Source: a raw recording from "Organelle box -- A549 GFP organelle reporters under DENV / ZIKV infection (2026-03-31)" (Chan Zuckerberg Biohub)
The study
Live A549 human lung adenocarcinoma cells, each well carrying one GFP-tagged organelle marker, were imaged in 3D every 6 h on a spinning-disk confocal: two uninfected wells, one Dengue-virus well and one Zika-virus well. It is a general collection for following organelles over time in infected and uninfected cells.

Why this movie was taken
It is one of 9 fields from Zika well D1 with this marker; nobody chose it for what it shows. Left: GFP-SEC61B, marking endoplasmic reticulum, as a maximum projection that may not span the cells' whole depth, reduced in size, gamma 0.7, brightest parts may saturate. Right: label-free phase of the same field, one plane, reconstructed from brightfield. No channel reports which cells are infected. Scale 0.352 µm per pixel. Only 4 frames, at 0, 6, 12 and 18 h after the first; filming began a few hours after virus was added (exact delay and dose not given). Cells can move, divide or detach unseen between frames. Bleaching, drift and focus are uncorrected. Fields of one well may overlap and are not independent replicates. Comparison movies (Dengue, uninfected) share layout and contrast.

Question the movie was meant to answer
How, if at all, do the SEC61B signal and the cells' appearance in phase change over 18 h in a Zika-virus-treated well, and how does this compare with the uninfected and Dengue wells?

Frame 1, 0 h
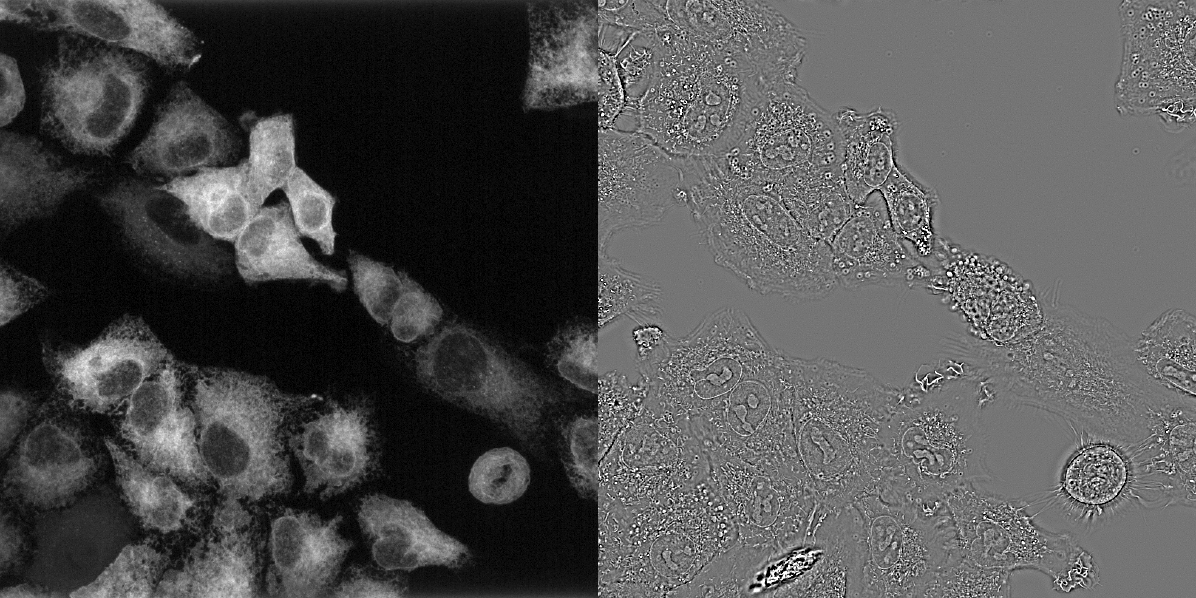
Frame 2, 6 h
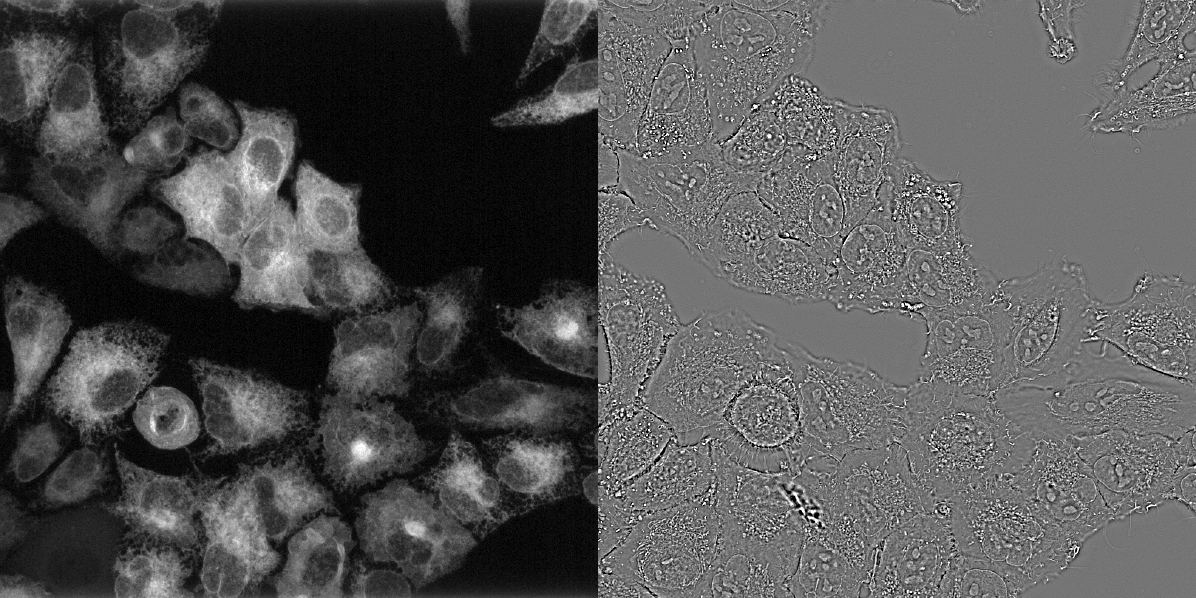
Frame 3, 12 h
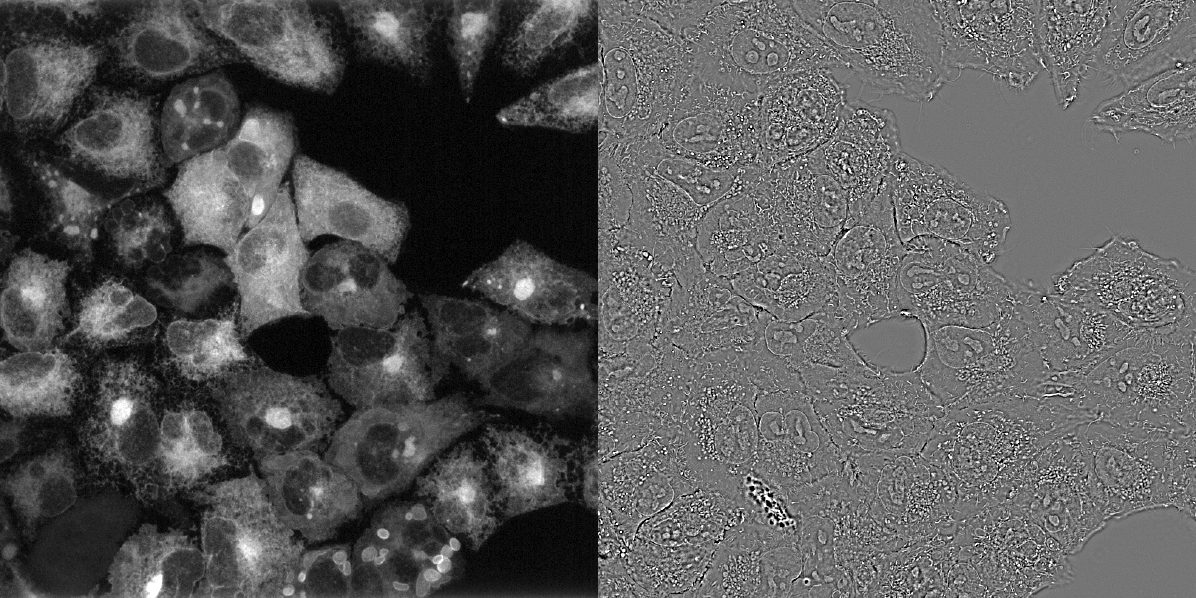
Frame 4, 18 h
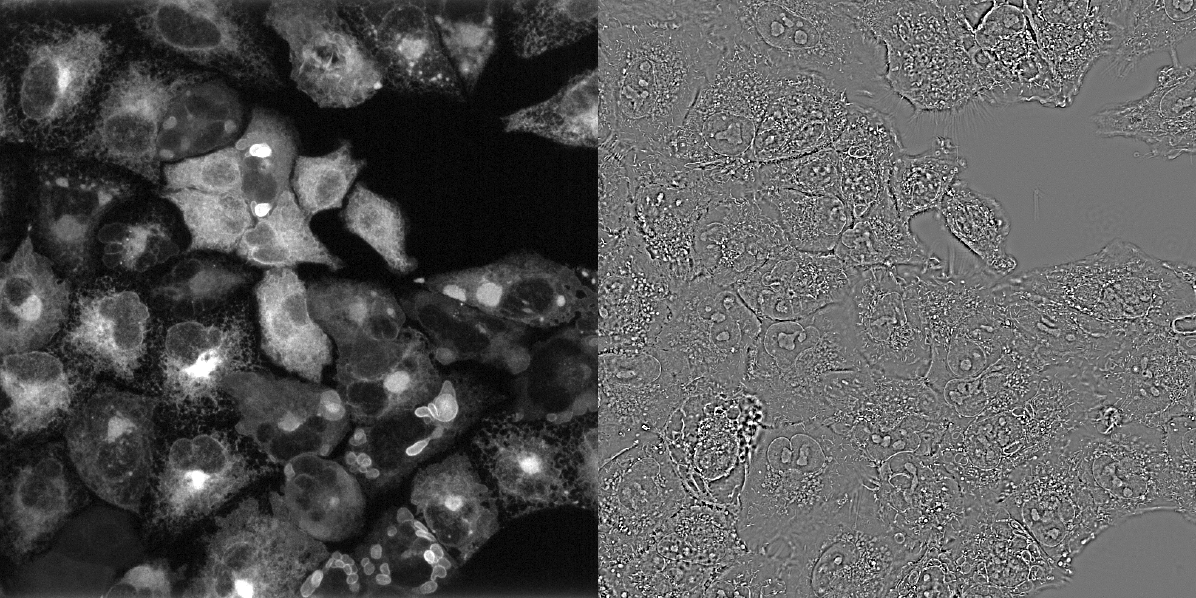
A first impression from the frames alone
Bright-rimmed ER bodies have no obvious vacuole-like counterpart in phase. The rimmed bodies are conspicuous in SEC61B, and several become elongated or bean-shaped, yet the matching phase area shows ordinary granular cytoplasm without clear vacuoles. Their interiors are also not obviously darker than the surrounding dim ER. Large fluid-filled ER vacuoles, as in the paraptosis-like vacuolation described for Zika in other cells, would be expected to be round, dark inside and visible in phase. The pattern fits better with membrane-dense or protein-dense bodies such as whorls, stacked sheets or condensed inclusions with a membrane shell. Only one phase plane is shown, so the test is weak.

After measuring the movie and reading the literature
Rimmed ER bodies do show up in phase
In cells from the Zika-treated well, the bright-rimmed endoplasmic reticulum bodies said to be missing from the label-free image are, as a group, outlined there (9 of 16 individually at 18 h, only 1 of 9 at 12 h), so phase cannot be used to rule out swollen, vacuole-like compartments.

What cannot be settled comes first: without single SEC61B planes, other phase planes, a luminal marker or an infection marker, the content and cause of these bodies are untested, and my one test for clear interiors in phase came out negative.

The first reader saw bright-rimmed ER bodies in Zika-well cells and argued that, since phase shows only granular cytoplasm there, they fit dense bodies or whorls better than fluid-filled vacuoles. The bodies are real: at 12 and 18 h, lower-right cells contain them, with a median diameter near 4.5 µm and some bean-shaped; no separate ones are seen earlier. The missing phase counterpart is not real for the group. With contrast stretched, many are traced by a thin closed phase line on the SEC61B rim. Sliding GFP-drawn contours over phase gives a sharp peak about one pixel from perfect overlap: z=10.9 for 16 bodies at 18 h and z=5.0 for 9 at 12 h. Rings picked automatically from GFP alone agree (z=9.6, n=30; z=5.0, n=10).

Singly the match is weaker: 9 of 16 pass at 18 h and only 1 of 9 at 12 h. At 12 h, then, a reader could fairly see no counterpart for most individual bodies.

Two further fields of the same well repeat the group result at 18 h (z=7.0 and 3.9; 3 of 14 and 2 of 9 singly), including a fan of partitioned sacs outlined in both channels. Two uninfected fields show no comparable bodies; one Dengue field has at most one doubtful example. With one Zika well, infection as cause is inference.

Could the data processing produce this? Maximum projection can fill interiors, because the upper and lower membrane cover them, so bright interiors say little. It cannot easily make phase lines follow GFP rims, as the channels are separate. Measured interior/rim of about 0.8 still exceeds an empty spherical shell (0.42-0.53 simulated), so flattening, internal membrane or content is needed. The single phase plane may hide outlines of bodies out of focus.

Best reading: swollen or remodelled ER sacs, about 50%, with shelled inclusions and whorls as live rivals, since a phase outline fits a dense body too and Sec61β-labelled whorls reach 10 µm. The nearest paper opened, a review, already describes ER-derived vacuoles in Zika-infected cells; the primary paper was unavailable and the record reports none of this. What is left is a correction: phase does register these bodies, so it cannot exclude vacuole-like ER.

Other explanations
1. Protein-dense inclusions with an ER shell, about 22%. FOR: interior GFP above an empty-shell model; phase interiors not clear; phase lines would outline a dense body too. AGAINST: no consistently bright phase interior in crops, but the display looks edge-enhanced, so density cannot be read.
2. ER whorls or stacked sheets, about 18%. FOR: Sec61β labels whorls, up to 10 µm in mammalian cells. AGAINST: distinct bright rims with a dimmer middle and partitioned sacs; whorls may better suit the solid juxtanuclear masses (inference).
3. Blebs, or ER draped round other vacuoles, about 10%. FOR: many bodies lie at a cell or nuclear edge. AGAINST: some are internal; the marker is ER membrane.
4. Chance overlap of phase granules with rims: rejected for the group at frame 4 (z=10.9 hand-picked, 9.6 automatic); not rejected for 8 of 9 single bodies at frame 3 or 7 of 16 at frame 4.

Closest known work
NEAREST OPENED: PMC6971992 (passages read), review: extensive ER-derived vacuoles in Zika-infected cells by time-lapse and electron microscopy, ending in paraptosis-like death (its ref. 28, Monel 2017). Same: ER-derived, vacuole-like compartments with Zika. Differs: no SEC61B/phase match in A549 in the passages read. Left as new: only that such rims coincide with phase outlines in live A549, a minor technical point.
PMC5470047 (Monel 2017): tried, not in the open collection, not read.
PMC7508361 (passages): vacuolation and ER membrane development in Zika-infected human myoblasts by electron microscopy; other cell type, fixed.
PMC9555206 (passages): vacuoles in 88% of Zika-positive neural progenitors; no SEC61B.
PMC10754076 (abstract and one passage): live Zika ER clusters merging into perinuclear replication compartments; resembles the solid juxtanuclear masses more.
PMC8026990 (passages): Sec61β-labelled whorls after chemical ER stress; no virus.
PMC9640912 (passages): Dengue raises perinuclear ER signal in live U2OS; no rimmed bodies in the passages read.

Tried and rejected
Unshifted per-body test: 6/19 and 3/10 significant; it ignores a consistent 1-px offset between channels. Three poor contours, (337,551), (328,408) and (445,407), were dropped before the shift test, as was frame-3 (384,559). A check per-body counts used an unmatched null; replaced by a check. Hand-picked centres were chosen after phase had been viewed; the automatic GFP-only selection removes that bias and keeps the group result, but its rings include ordinary ER mesh. Interior phase texture: uninformative or against. Ring counts at frame 4 of 30, 10 and 16 in Zika, 8 in Dengue (18 at its frame 3), 2 and 1 in uninfected: crude support only. A separate nuclear-envelope positive control was not run; the bodies visibly outlined at frame 4 serve as the positive case.

